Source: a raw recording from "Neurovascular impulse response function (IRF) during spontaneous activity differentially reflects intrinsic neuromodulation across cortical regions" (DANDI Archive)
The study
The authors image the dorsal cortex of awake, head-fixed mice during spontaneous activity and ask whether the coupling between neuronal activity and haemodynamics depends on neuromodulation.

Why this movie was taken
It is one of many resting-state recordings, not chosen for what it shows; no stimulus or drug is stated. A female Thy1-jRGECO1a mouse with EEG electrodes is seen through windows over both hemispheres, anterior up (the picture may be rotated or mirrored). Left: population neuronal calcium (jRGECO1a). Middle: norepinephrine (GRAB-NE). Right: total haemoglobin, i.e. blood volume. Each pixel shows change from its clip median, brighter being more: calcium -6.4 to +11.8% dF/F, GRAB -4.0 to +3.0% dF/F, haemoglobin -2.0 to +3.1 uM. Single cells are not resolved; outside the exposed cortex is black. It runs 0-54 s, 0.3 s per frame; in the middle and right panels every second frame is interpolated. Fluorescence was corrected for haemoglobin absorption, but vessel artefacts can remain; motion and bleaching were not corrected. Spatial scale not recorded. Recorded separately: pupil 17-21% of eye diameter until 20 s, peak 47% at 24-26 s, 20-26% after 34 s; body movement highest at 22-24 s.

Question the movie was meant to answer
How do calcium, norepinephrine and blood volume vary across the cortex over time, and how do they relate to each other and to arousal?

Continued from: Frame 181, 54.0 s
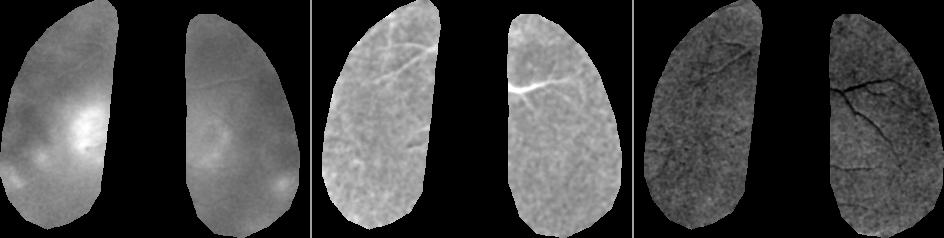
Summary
Excitatory networks, vessel tone and probably locus coeruleus output interact here on different spatial scales. At low arousal (0-20 s, and again after about 34 s), cortical networks alternate between brief local bursts, often mirrored across hemispheres (1.5, 9.6, 47.1 s), and down-state-like pauses (3.0, 5.4, 8.1, 36.0 s). Blood volume partly follows local bursts by about a second, but it mostly rises and falls over both hemispheres together, most strongly in the dilation at 18.6-19.8 s, which follows a paired medial burst at 18.3 s. As the mouse moves and its pupil dilates, mid-cortical networks surge at 21.3-24.0 s, GRAB-NE climbs widely, most clearly after 22.8 s, and blood volume concentrates over the active territory by 24.6-25.2 s. Calcium drops by 26.1 s while GRAB-NE is still high. GRAB-NE then declines only partly, staying about 1% above its early level to the end, and blood volume falls by 29.4 s despite a strong burst at 29.1 s. Later volume swings are partly too fast for typical vasomotion and may include breathing or motion. The clip ends with a strong left medial burst at 54.0 s.

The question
The movie answers this partly. Calcium varies as fast local patches, blood volume as broad swings plus delayed local rises, and GRAB-NE as one large, nearly cortex-wide rise during arousal. Lateral-to-medial differences in calcium precede those in blood volume in every state: correlation about 0.55 at 0.9 s before arousal, 0.7-0.8 at 1.5-1.8 s around it, and 0.4-0.5 at 0.9-1.2 s afterwards. Tighter coupling during arousal is therefore suggested, but GRAB-NE, movement and a large calcium surge coincide in a single episode, so their effects cannot be separated. At low arousal GRAB-NE often mirrors haemoglobin, vessels included (43.5, 54.0 s), probably from residual absorption. The rise at 23-26 s goes with rising mid-cortical haemoglobin, against simple absorption, but a norepinephrine-insensitive sensor in another mouse rose by a similar 1.7% during movement. Elsewhere GFP without any sensor function imitated a serotonin sensor's signal (PMC10853926), so the rise fits norepinephrine without proving it. Its persistence after the pupil shrank favours a real or slowly cleared signal, since the control's rise ended within seconds.

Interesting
1. Vessels dilate generally at 18.6-19.8 s, as the pupil just begins to leave its small range, without a calcium rise of comparable extent. This could be a vascular change tied to sleep or a state transition; in other mice sleep raises blood volume far more than sensory stimulation (PMC7758068). I am sure of the filling, unsure of its cause. Test: align many such events to EEG, respiration and arteriole diameter, and manipulate locus coeruleus activity.

2. Strong lateral bursts are followed by clear local filling on the right near 10-11 s but by none at 29.1 s, soon after arousal. Lingering norepinephrine or a shared constriction may mask local dilation; I am moderately sure of the contrast, and the mechanism is a guess. Test: compare vascular responses to calcium-matched bursts at high and low norepinephrine.

3. Foci are often mirrored, yet sometimes one-sided (6.9 s) or staggered by 0.3 s or more (left before right at 40.8-41.1 s). Callosal input may recruit partners only when local excitability permits. The asymmetry is clear; the mechanism is a guess. Test: measure interhemispheric lags across recordings, then silence callosal or thalamic inputs separately.

